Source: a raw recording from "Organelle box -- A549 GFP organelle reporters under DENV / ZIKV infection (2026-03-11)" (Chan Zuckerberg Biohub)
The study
Live A549 human lung adenocarcinoma cells, each well carrying one of six GFP-tagged organelle markers, were imaged in 3D every 6 h on a spinning-disk confocal: two uninfected replicate wells, one Dengue-infected and one Zika-infected well per marker. The collection allows organelle reporters to be compared between conditions.

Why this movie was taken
It is one of 9 Zika fields (well D5) for this marker; uninfected (A5, B5) and Dengue (C5) fields serve as comparison. It was not chosen for what it shows and may be uneventful. Left: GFP-tagged EDC4, a P-body marker, as a maximum projection that may not span the whole cell depth (gamma 0.7, fixed contrast; brightest parts can saturate). Right: label-free phase, one plane. Scale 0.353 µm per pixel. Only 4 frames, at 0, 6, 12 and 18 h after the first; filming began a few hours after virus was added, exact delay and dose not given. No channel reports which cells are infected. Cells can move, divide or detach unseen between frames. No correction for bleaching, drift or focus.

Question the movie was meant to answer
In a well given Zika virus, do the distribution and brightness of EDC4-GFP, and the cells' shape and number, change over 18 h, and if so how?

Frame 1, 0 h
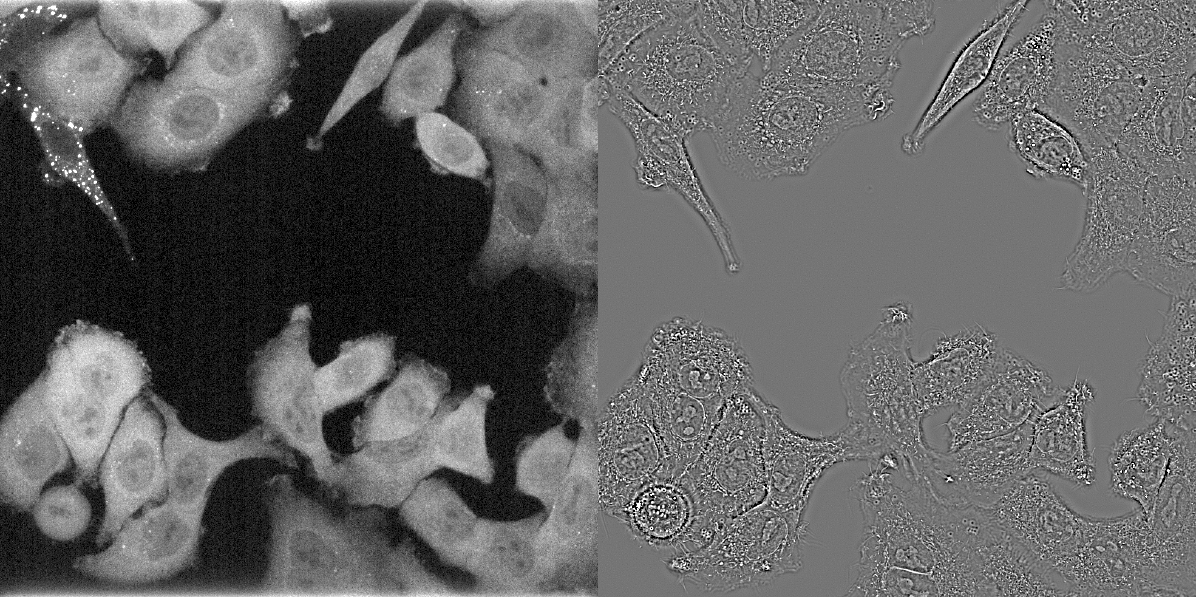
These A549 lung epithelial cells carry GFP-tagged EDC4, a scaffold that helps couple DCP1 and DCP2, the enzymes that remove the mRNA cap and commit a transcript to decay. EDC4 exchanges between the cytosol and P-bodies, condensates of decay factors and untranslated mRNA. Zika replicates its RNA in the cytoplasm, and in other work West Nile and dengue viruses reduced P-bodies, West Nile by diverting their components, while yellow fever virus did the opposite [PMC6513825]. The experiment asks whether EDC4 redistributes as infection proceeds, and whether cells change shape or are lost.

At this first time point, already a few hours after virus addition, most cells hold EDC4-GFP as a diffuse cytoplasmic pool, dimmer over nuclei and nucleoli, with only sparse dots, most of them faint. The exception is at the upper left, where an elongated cell and its neighbour at the field edge carry many bright puncta over a dim cytosol. These are probably P-bodies, though other aggregates are possible. An uninfected well of this dataset holds a similar punctate, dim cell at the same time, so infection is not needed for this state; whether it reflects reporter expression or another cell-specific condition cannot be told.

The cells form spread islands with ruffled free margins around open substrate, plus a few spindle-shaped cells. One rounded cell at the lower left may be entering mitosis or detaching. Widespread cell damage is not evident.

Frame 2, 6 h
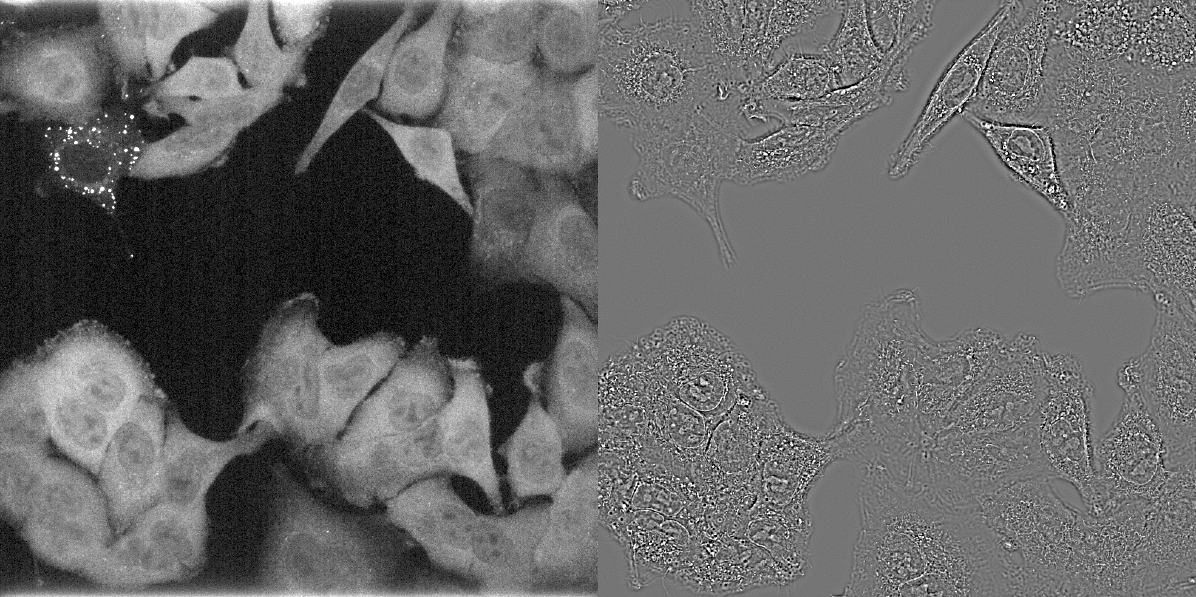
The cells are mainly migrating, rearranging and probably dividing, with little sign so far that EDC4 is being redistributed across the population. Nearly all still hold it as a diffuse cytoplasmic pool with only sparse dots. In the lower middle island, cells have broadened and closed the gap between them, as motile epithelial cells do through actin-driven spreading. In the upper island, two broad cells with large nuclei have given way to several narrower cells with smaller nuclei, which fits division of one or both.

At the upper left, the elongated punctate cell has probably shortened and spread: its bright EDC4 bodies now surround the nucleus, while a thin trailing process remains near its former tip. Their persistence, with the cytosol still dim, suggests a lasting cell-specific state rather than a brief stress response. The punctate neighbour has probably slipped largely out of view, since only a couple of puncta remain over dim cytoplasm at the field edge.

The rounded lower-left cell is gone, and spread cells whose two nuclei lie close together occupy its place. Completed division fits best, but detachment is possible. Widespread rounding or loss is absent, so any infection has not yet produced obvious cytopathic damage here.

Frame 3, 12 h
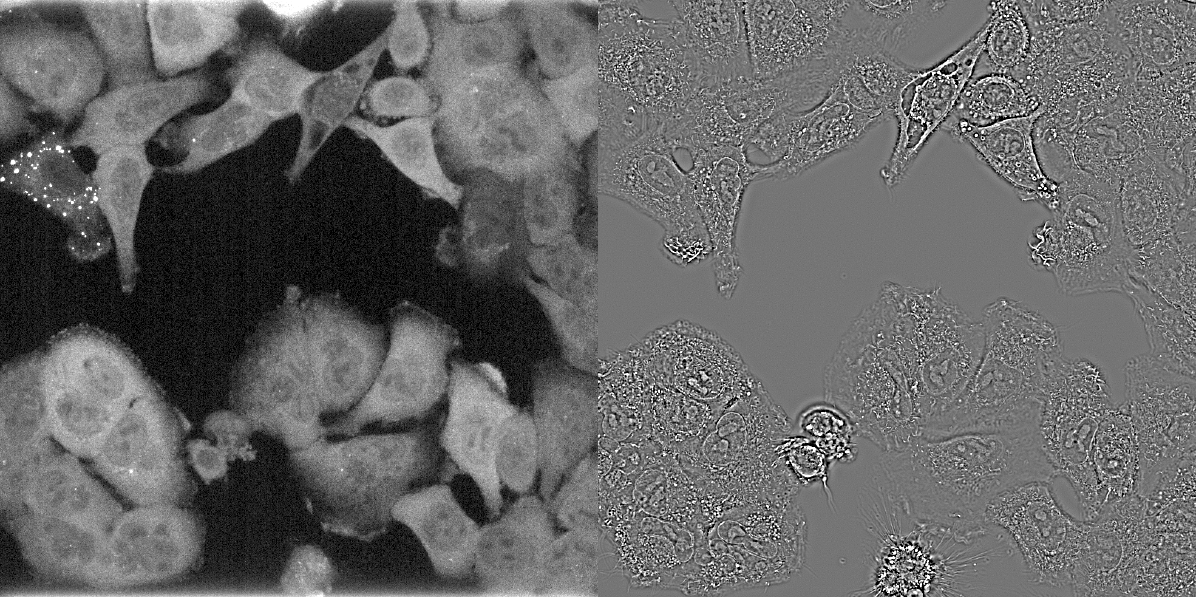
A few cells are now rounding, vacuolating or possibly dying, while the population's EDC4 stays mostly diffuse with sparse dots. The cell that had bridged the lower-left and middle islands is no longer spread there; near where its process ran lies a cluster of rounded, blebbed bodies still containing EDC4-GFP. It may be that cell retracting and dying, though two blebbing daughters late in division could look similar. At the bottom edge, a cell has rounded up on radiating retraction fibres, where a dim spread cell lay before; this fits mitosis or detachment.

The spindle-shaped cell at the top centre, probably the same one as at 6 h, has gained large compartments with less EDC4 than the cytosol and sharp phase outlines. Their signal stays well above that of open substrate, so they are likely fluid-filled vacuoles within the cell. In other work Zika causes massive ER-derived vacuolation [PMC6971992], but one such cell, with no infection marker, cannot establish that cause; uninfected cells can also vacuolate. Beside it, two smaller cells occupy the place of one larger cell, probably after division.

At the upper left, the punctate cell has drawn in its thin process and ends in a ruffled or blebbed margin. Its EDC4 bodies persist over a dim cytosol, strengthening the case for a stable cell-specific state. Nearby cells still spread and extend into open substrate.

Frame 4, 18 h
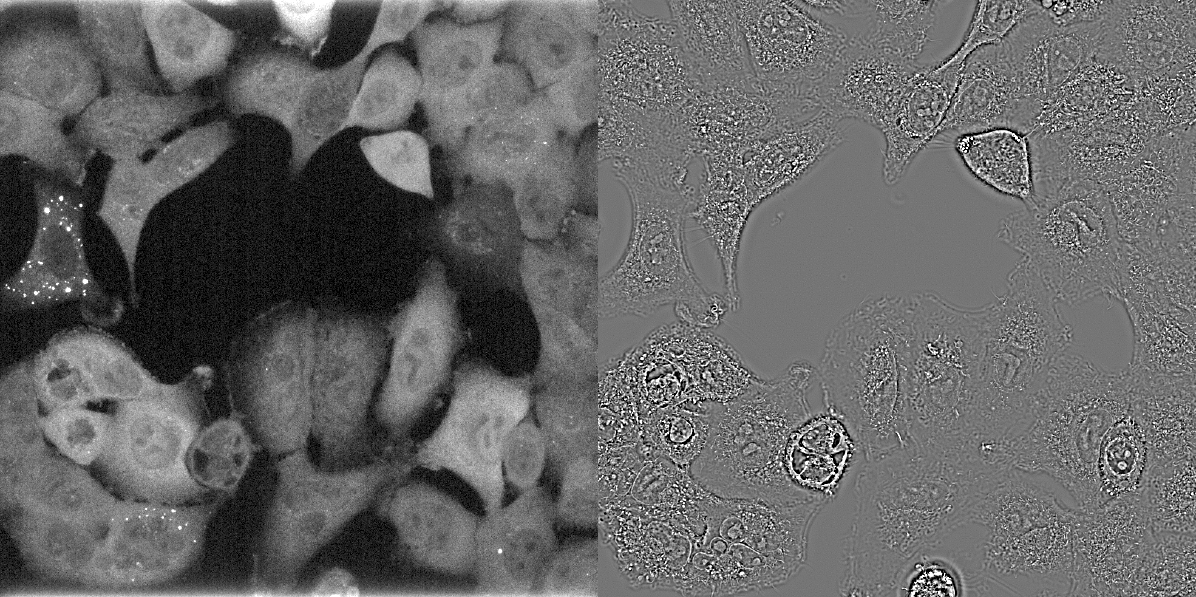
Vacuoles are now clear in two places, while most cells still spread with diffuse EDC4. In the lower-left island, an EDC4-poor crescent has opened beside a round, nucleus-like body. A compact neighbour holds a dark round body, but this is only about as dim as nearby nuclei and is probably its nucleus. Where the blebbed cluster lay, a rounded body about 22 µm across holds large fluid-like compartments divided by EDC4-containing strands; it may be the same cell, more damaged or dying. The top-centre cell, if followed correctly, has respread without its large vacuoles, suggesting they can resolve.

A cell in the lower-left island has gained about a dozen bright EDC4 puncta while keeping a brighter cytosol than the persistently punctate cell, which has changed shape. The same cell holds several round nuclear profiles and already had a lobed or multiple nucleus at 12 h, so abnormal division may matter as much as stress. P-body assembly is plausible, perhaps with mRNAs leaving translation.

The bottom-edge cell, if the same and only partly in view, remains rounded without visible retraction fibres; detachment or death now fits better than mitosis. Near the upper right, a bright cell has contracted and regained about the brightness it had when compact at 0 h, so thickness is the likely cause. Across the field, EDC4 signal per cell area is about a fifth lower than at 0 h, but uninfected fields also dim, so spreading or bleaching may explain it. Without infection labels, Zika's role stays unproven.

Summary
EDC4 supports mRNA decapping and moves between the cytosol and P-bodies, so its distribution reflects how much of it is held in condensates. At 0 h most A549 cells held it diffusely with sparse dots, while an elongated upper-left cell and its neighbour carried many bright puncta over a dim cytosol. Through 6 h cells migrated, spread and probably divided, closing a gap in the lower-middle island. The elongated cell, followed with some uncertainty, kept its puncta through 18 h while changing shape; its neighbour largely left the field.

By 12 h a spindle-shaped cell had vacuolated, a blebbed cluster had appeared where a cell had bridged the lower islands, and a bottom-edge cell had rounded up. By 18 h a vacuole had opened in one lower-left cell, and a rounded, vacuole-filled body lay where the cluster had been. The spindle-shaped cell had probably recovered. A lower-left cell with several nuclear profiles, nearly free of bright puncta at 12 h, had gained about a dozen, while its neighbours stayed diffuse.

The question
The movie answers this partly. It describes changes in the well but cannot attribute them to Zika, because infected cells are unmarked and each condition has few wells. EDC4 did not redistribute across the population: most cells remained diffuse at 0, 6, 12 and 18 h. Puncta persisted in one cell, probably the same throughout, and appeared late in another (12 to 18 h). EDC4 signal per cell area fell steadily, by about 20%, while the total over the field stayed nearly constant and cell-covered area rose from about 50 to 62%. This suggests cells spreading thinner, perhaps with bleaching. Three uninfected fields also dimmed, by about 10 to 25%, and three fields of the Zika well by about 20 to 35%, so a virus effect is not shown. Rounding and vacuolation appeared in a minority at 12 and 18 h. Large vacuoles were also conspicuous in several cells of another field of the Zika well at 18 h but not evident in the three uninfected fields, which makes a link to infection plausible, not proven. There is no obvious net cell loss, although division, death and movement across the field edge prevent an exact count.

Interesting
1. The persistently punctate cell has a dim cytosol, whereas brighter cells have few puncta. Similar cells occur in an uninfected field, so infection is not required. In another field of the Zika well a punctate cell appears to divide and punctate cells follow in its place, suggesting a heritable state. P-bodies normally disassemble in mitosis and begin to re-form late in cytokinesis, with no memory of their number [PMC3534667]. Differing reporter expression, mRNA supply, phosphorylation or aggregation could explain it. Confidence is high that infection is not needed, low on cause. Co-stain DCP1A and DDX6, then release mRNA from P-bodies with cycloheximide: true P-bodies should shrink.

2. One lower-left cell gained puncta between 12 and 18 h while keeping a brighter cytosol, and its nucleus looks multiple or fragmented. This could be P-body assembly during stress or a consequence of abnormal division. Confidence is high that puncta appeared, low on cause. Image every few minutes, then stain for DNA, viral envelope protein, DDX6 and the stress-granule protein G3BP1.

3. Vacuoles appeared in a few cells and probably resolved in one. They could be swollen ER, macropinosomes or, in the lower-left island, space around an engulfed cell. Zika is known to cause ER-derived vacuolation in other work [PMC6971992]. Confidence is high for EDC4-poor compartments, low for origin and recovery. Use ER and membrane markers, dextran uptake and frequent 3D imaging, with viral staining and uninfected controls.

